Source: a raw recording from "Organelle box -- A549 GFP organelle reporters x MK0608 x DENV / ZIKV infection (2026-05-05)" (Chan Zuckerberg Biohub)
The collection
Live A549 human lung adenocarcinoma cells, each well with one GFP organelle marker and one mCherry virus reporter, uninfected or infected with dengue or Zika virus, with MK-0608 (an inhibitor of viral genome replication) or its solvent DMSO. Filmed in 3D on a spinning-disk confocal.

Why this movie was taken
It is one field of well E3, uninfected with 30 µM MK-0608, a drug-only control beside uninfected DMSO (E2) and Zika-infected DMSO (E4) wells. Top left: GFP-SEC61B, an endoplasmic reticulum marker (maximum projection, perhaps not the whole cell depth). Top right: label-free phase, one plane. Bottom left: mCherry pAL17, a Zika translocation sensor; from general knowledge, such sensors are anchored in the endoplasmic reticulum and move into the nucleus once cut by viral protease. Bottom right: merge, GFP green, mCherry magenta. Four frames, 0, 6, 12 and 18 h after the first; 0.353 µm per pixel. Fluorescence is shown at gamma 0.7 with fixed contrast; the brightest parts can saturate. No correction for bleaching, drift or focus. Cells can move, divide or detach unseen between frames. The field was not chosen for what it shows.

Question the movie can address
In uninfected cells given the drug, what do the endoplasmic reticulum marker, the sensor's distribution and the cells do over 18 h, if anything?

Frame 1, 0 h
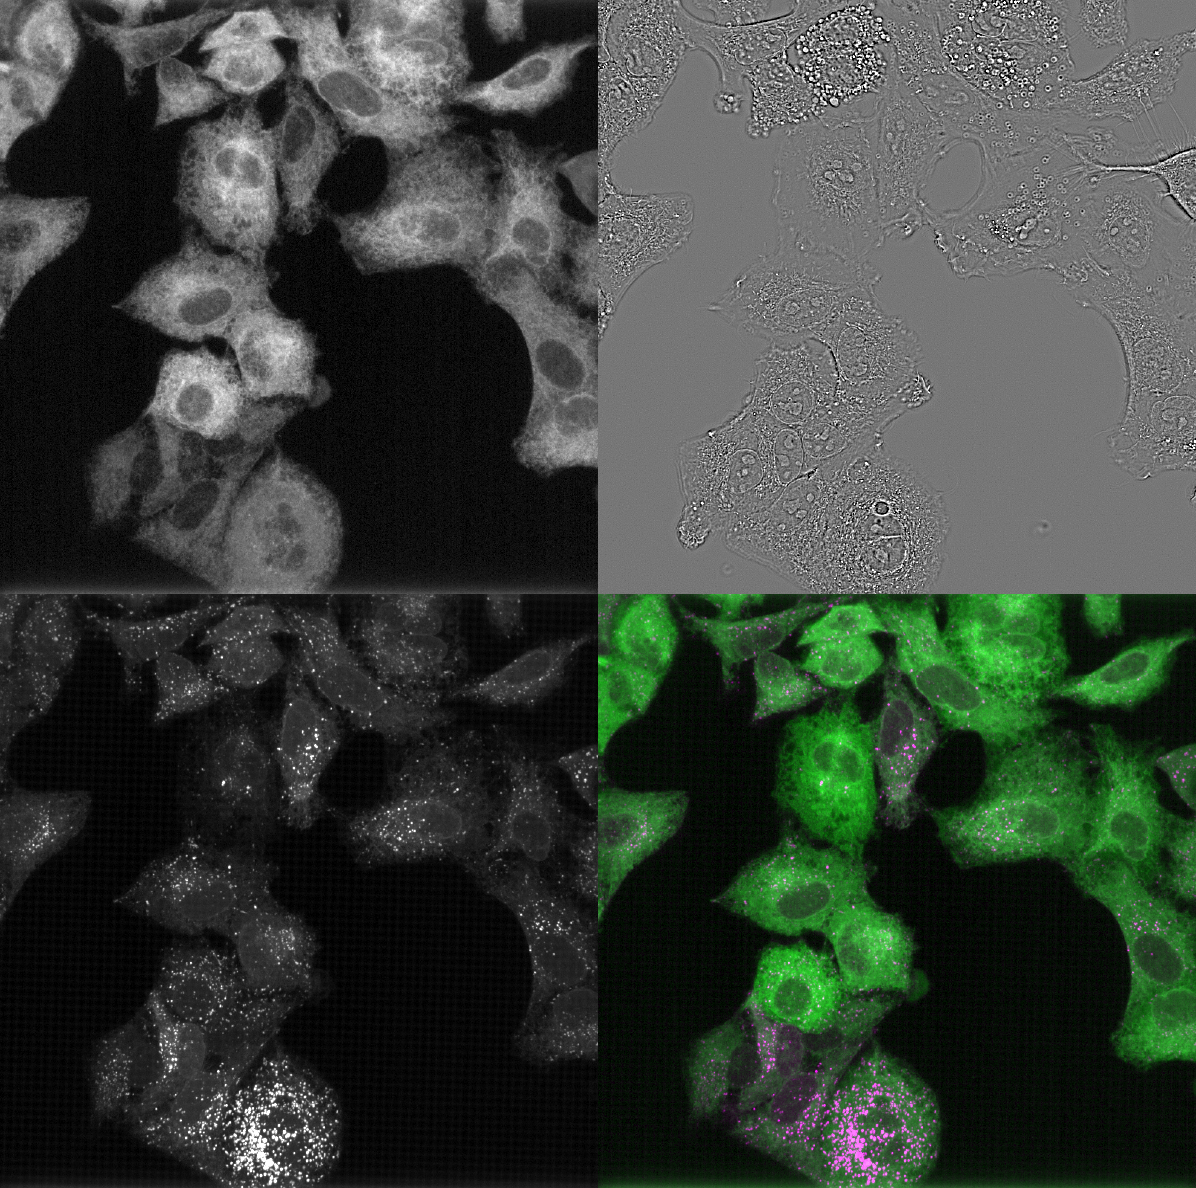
These A549 lung carcinoma cells carry two reporters that share a compartment. SEC61B is a subunit of the ER translocon, so GFP-SEC61B traces the membrane network where secretory proteins are made, which is continuous with the nuclear envelope. Flaviviruses remodel this membrane for replication, and the pAL17 sensor is probably tethered there until viral protease frees its mCherry to enter the nucleus. With no virus, MK-0608 has no viral polymerase to inhibit, so the well tests whether the drug, the reporters or culture alone change the cells.

At the outset the cells are attached and well spread in patches, with about 40% of the field still open. Their ER looks intact, dense around the nucleus, lacier toward the edges, and rimming many nuclei, though expression differs from cell to cell. The sensor is mostly in cytoplasmic puncta over a faint haze, and one large, apparently binucleate cell is packed with them and holds a vacuole about 6 µm wide against one nucleus. Such puncta are probably mCherry accumulating in lysosomes, which it resists, or aggregates, rather than ER-bound sensor. The haze lies over nuclei about as strongly as over cytoplasm, in strong- and weak-GFP cells alike, perhaps partly from ER above or below the nucleus. It only stands out in the merge where GFP is weak. None is strongly filled, so baseline nuclear signal is low without being zero. Phase shows several cells crowded with round vesicles or droplets, so the population is already uneven.

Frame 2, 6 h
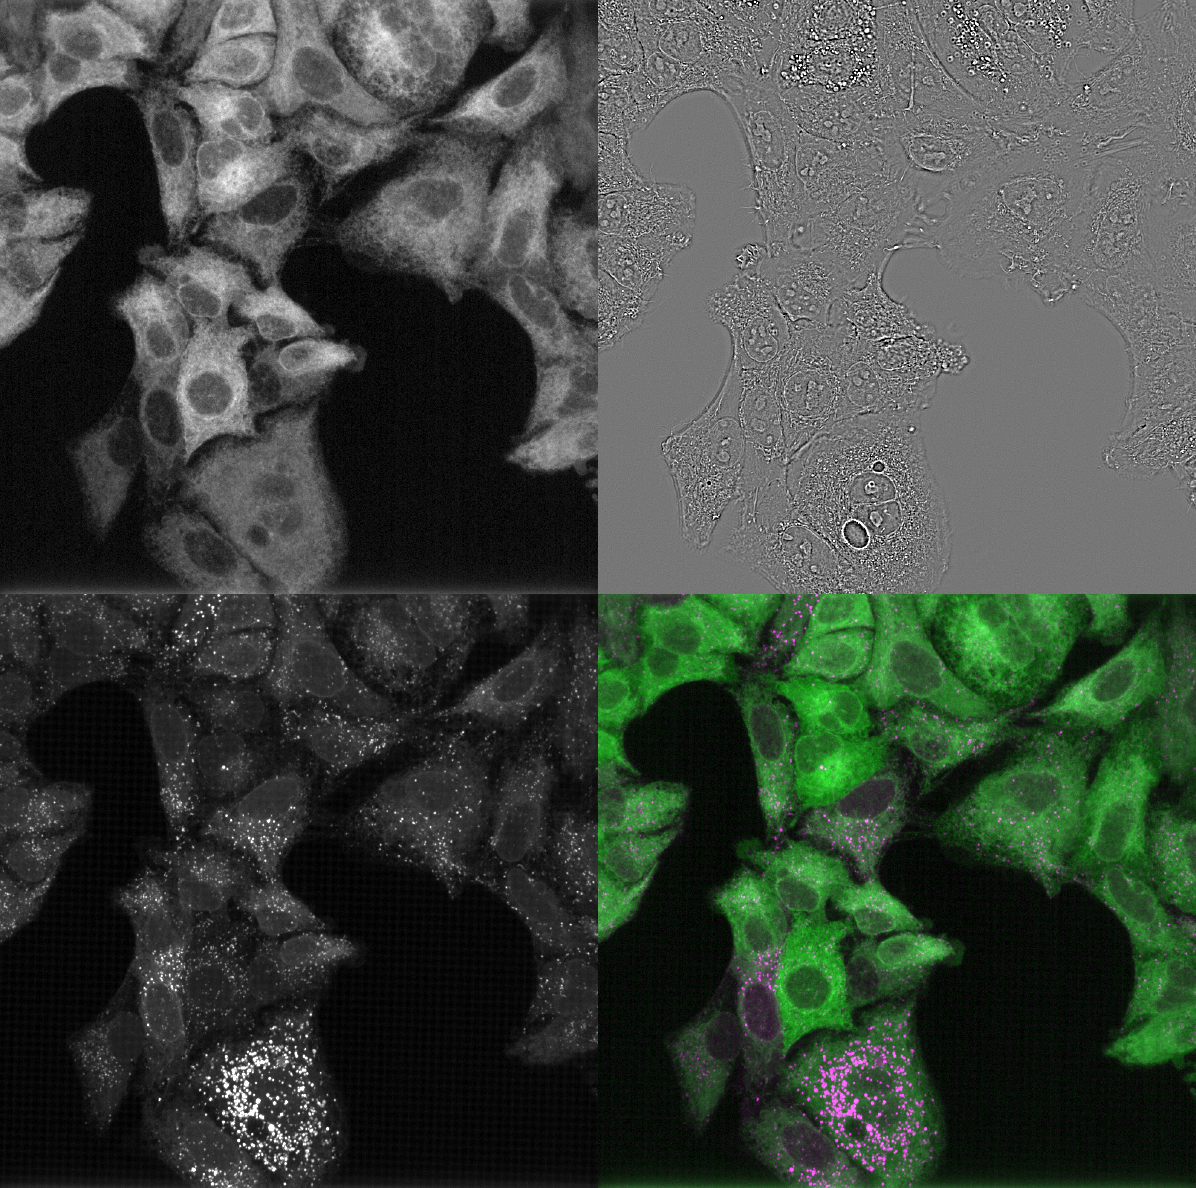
The population is still growing and moving under the drug. The cell with strong GFP-SEC61B and very little sensor has apparently divided: two adjacent cells now share that unusual signature where there was one. Just below, several smaller cells occupy the place of two larger ones, probably also daughters, though migration in the unseen six hours could contribute. Cells have also closed the small gap in the upper patch, and open area has fallen from about 42% to 33% of the field. MK-0608 therefore has not obviously stopped proliferation, though without the DMSO well a slowing cannot be excluded.

The ER remains a perinuclear-to-peripheral network with clear nuclear rims, even in the smaller cells, so it has probably reassembled normally after mitosis. The sensor stays in cytoplasmic puncta, and its haze over nuclei is still no stronger than the baseline and about equal to the cytoplasm, unlike protease-driven release, which should concentrate it in the nucleus. The puncta-packed cell survives and is vacuolating further: besides a small vacuole like the one at the start, it now has a second, sharp-edged one about 10 µm across by its other nucleus, which excludes ER and puncta. Being a single case, and under way at the first frame, it cannot be blamed on the drug.

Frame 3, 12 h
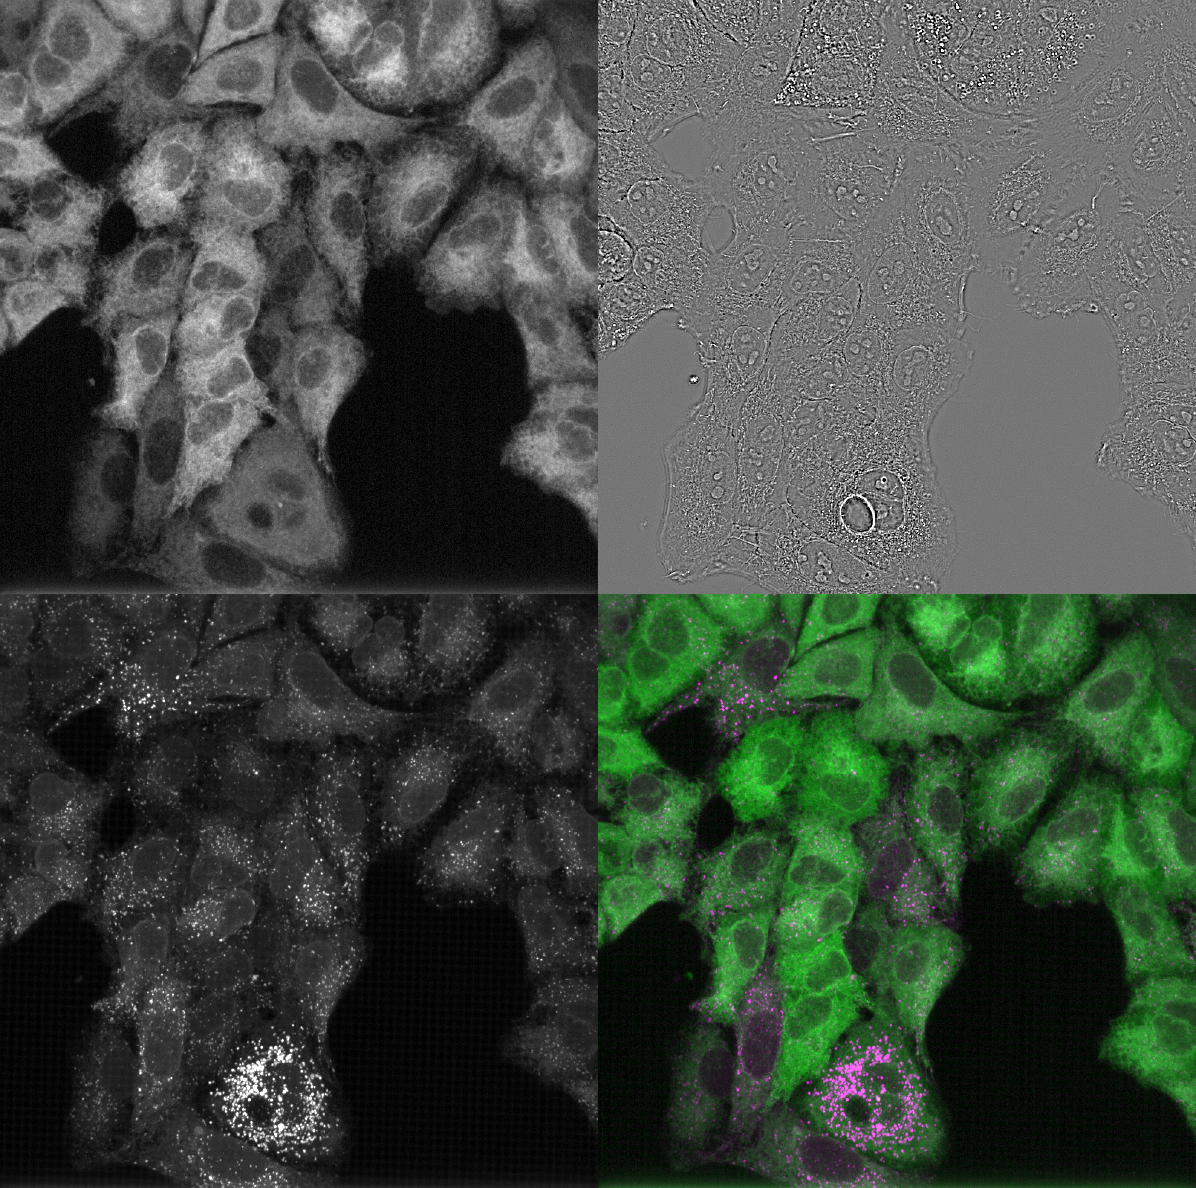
The cells keep proliferating and have closed much of the open space, which is down to about 22% of the field. The single cell with strong GFP-SEC61B and sparse sensor in the central column at 6 h is now probably two: an adjacent, similarly bright pair occupies its place, with another close pair just above. The two daughters inferred earlier have spread side by side. The left patch and central column have joined across the upper part of their former gap, leaving two small holes there; spreading, migration and division probably all contribute.

The ER stays reticular with clear nuclear rims, arguing against gross disruption by 12 h of drug. The sensor remains in cytoplasmic puncta. The haze over nuclei is unchanged and still matches the cytoplasm, so proliferation and crowding have not produced protease-like translocation. In the puncta-packed cell the large vacuole has grown from about 10 to 13 µm across and now presses against a nucleus, while the small one is no longer evident, so the large one may have fused with it or taken in fluid. The cell occupies less area, perhaps because neighbours crowd it, but remains attached, so the vacuole has not been rapidly lethal.

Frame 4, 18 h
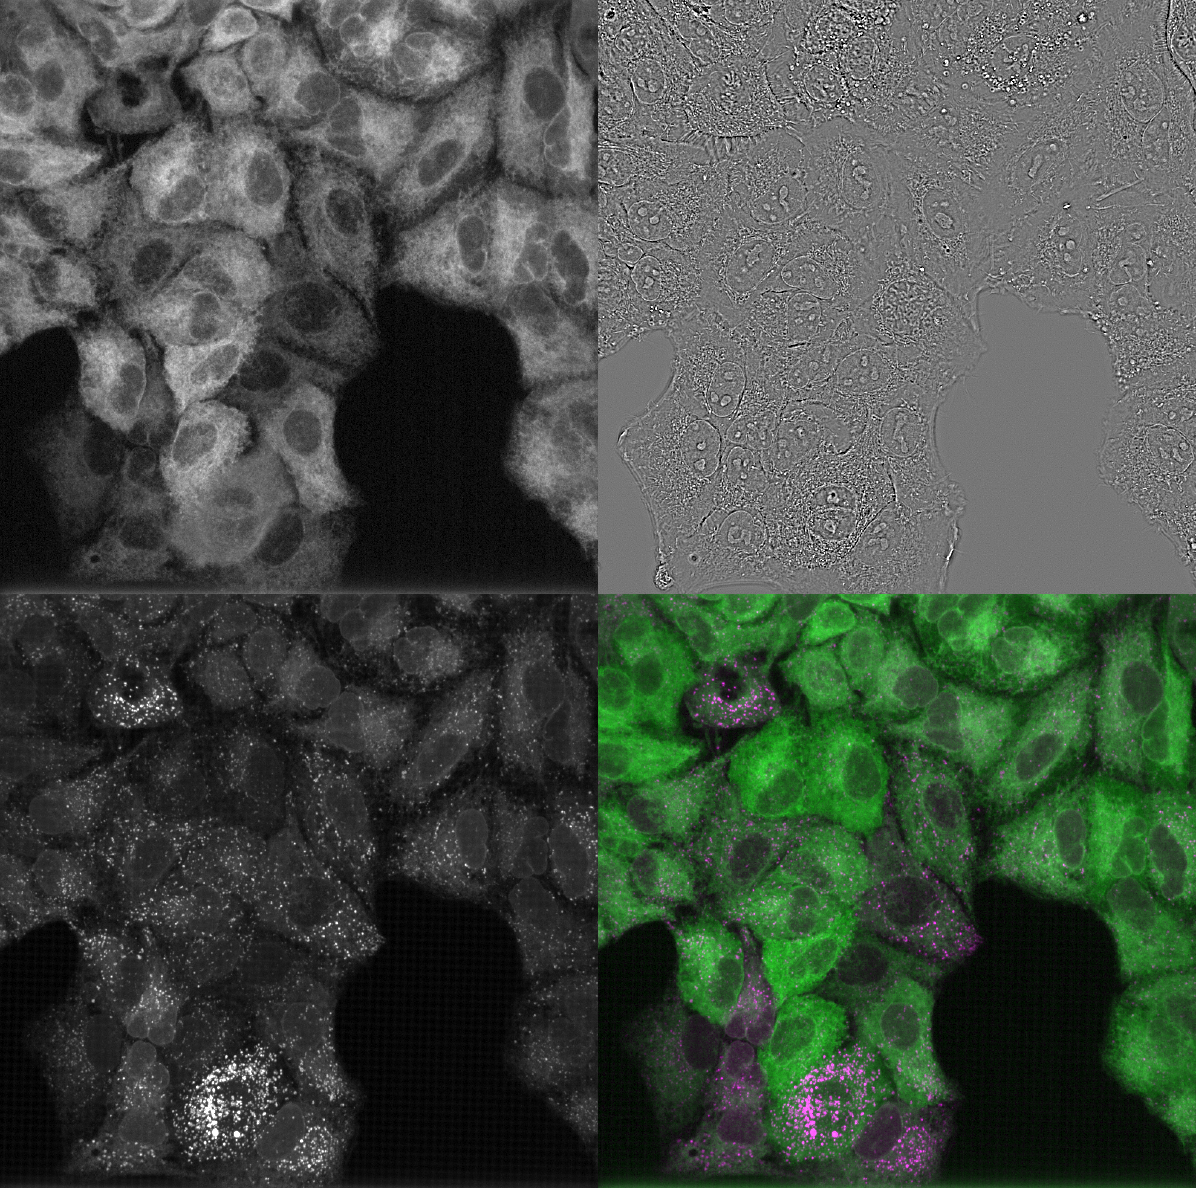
Cells are now caught in mitosis under the drug. The sensor-rich cell beside one hole has drawn in, leaving retraction fibres, and phase shows short bars that look like condensed chromosome arms in place of its nucleus and nucleoli. Its nuclear rim is gone, and ER and sensor haze are both excluded from a dark central region where the chromosomes lie. In open mitosis the envelope disassembles while membranes are kept off the chromosomes (PMC8129912), so this is probably prometaphase or metaphase rather than a dying cell. A low-GFP cell at the edge of the central column has a nucleus filled with coarse threads and no nucleoli, with a faint remaining rim, probably prophase.

Other divisions are probably recent. The low-GFP cell with the hazy nucleus is replaced by two facing cells with small, partly lobed nuclei, as expected soon after mitosis. The bright pair from 12 h has moved apart, and the two small holes have largely closed, although the large open areas remain.

The puncta-packed cell has cleared its vacuole: cytoplasm fills the space beside its two nuclei. It probably expelled the contents or shrank it, so the vacuole was reversible.

The interphase ER remains reticular and the sensor punctate. No nucleus fills strongly, so 18 h of drug without virus gives neither obvious ER collapse nor protease-like sensor release here, though subtler effects need the DMSO well.

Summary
GFP-SEC61B marks the ER network and nuclear envelope. The pAL17 sensor, presumably anchored in the same membrane, should release mCherry into the nucleus only when viral protease cuts it. With no virus, neither that protease nor MK-0608's viral polymerase target is present.

At 0 h the spread A549 cells carried reticular ER, punctate sensor and a faint haze about equally strong over nuclei and cytoplasm. By 6 h the cell with strong GFP and little sensor had probably become two. More probable daughter pairs appeared by 12 h, in the central column, and by 18 h, in a low-GFP cell. At 18 h one cell was probably in prometaphase or metaphase, with condensed chromosomes excluding ER and sensor, and another probably in prophase. Division, spreading and migration together cut the open area from about 42% of the field to 17%. One puncta-packed cell held a 6 µm vacuole at 0 h, gained a second of about 10 µm at 6 h that reached 13 µm by 12 h, and had cleared both by 18 h. The interphase ER stayed reticular and the sensor mainly punctate.

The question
The movie answers partly. All four frames show reticular ER with clear rims around interphase nuclei, sensor mainly in cytoplasmic puncta and no strongly filled nucleus, so drug exposure without virus produced no obvious ER collapse or protease-like release in this field. In a Zika-infected DMSO field, many nuclei were brightly filled by 18 h, at two to three times the brightest nucleus measured here, so the sensor and display could have shown release. Probable daughter pairs, mitotic cells and increasing cover show that growth was not blocked. Two uninfected DMSO fields lost about 37% and 57% of their open area, against 59% here, so there is no sign of a gross slowing, although cover is not a division rate. Few fields cannot exclude slower division, modest ER or sensor changes, or a drug effect on the vacuole. Six-hour gaps hide most mitoses and any deaths.

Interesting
1. The sensor haze over a nucleus follows the haze in the same cell's cytoplasm, not its GFP level; it merely looks clearer in low-GFP cells because less GFP masks it in the merge. Some may come from ER above or below the nucleus. Confidence in the pattern is moderate, in the source low. Test by measuring nuclear-to-cytoplasmic mCherry in single optical sections with an uncleavable sensor.

2. Of two upper patches crowded with round bodies in phase at 0 h, one looks less crowded by 18 h and the other changes little. Cells may be using up lipid droplets or clearing vesicles, but one focal plane and cell movement could mimic this, and such cells also occur without drug. Confidence is low. Test with a neutral-lipid dye and lysosomal marker in 3D, with and without drug.

3. The puncta-packed cell appears binucleate, did not visibly divide, and grew then cleared a large vacuole. Heavy sensor storage may reflect failed cytokinesis or a stressed, non-cycling state with active endolysosomes. Confidence is high in the growth and clearance, low in the cause. Test with LAMP1, a fluid-phase tracer, a cell-cycle reporter and minute-scale imaging.

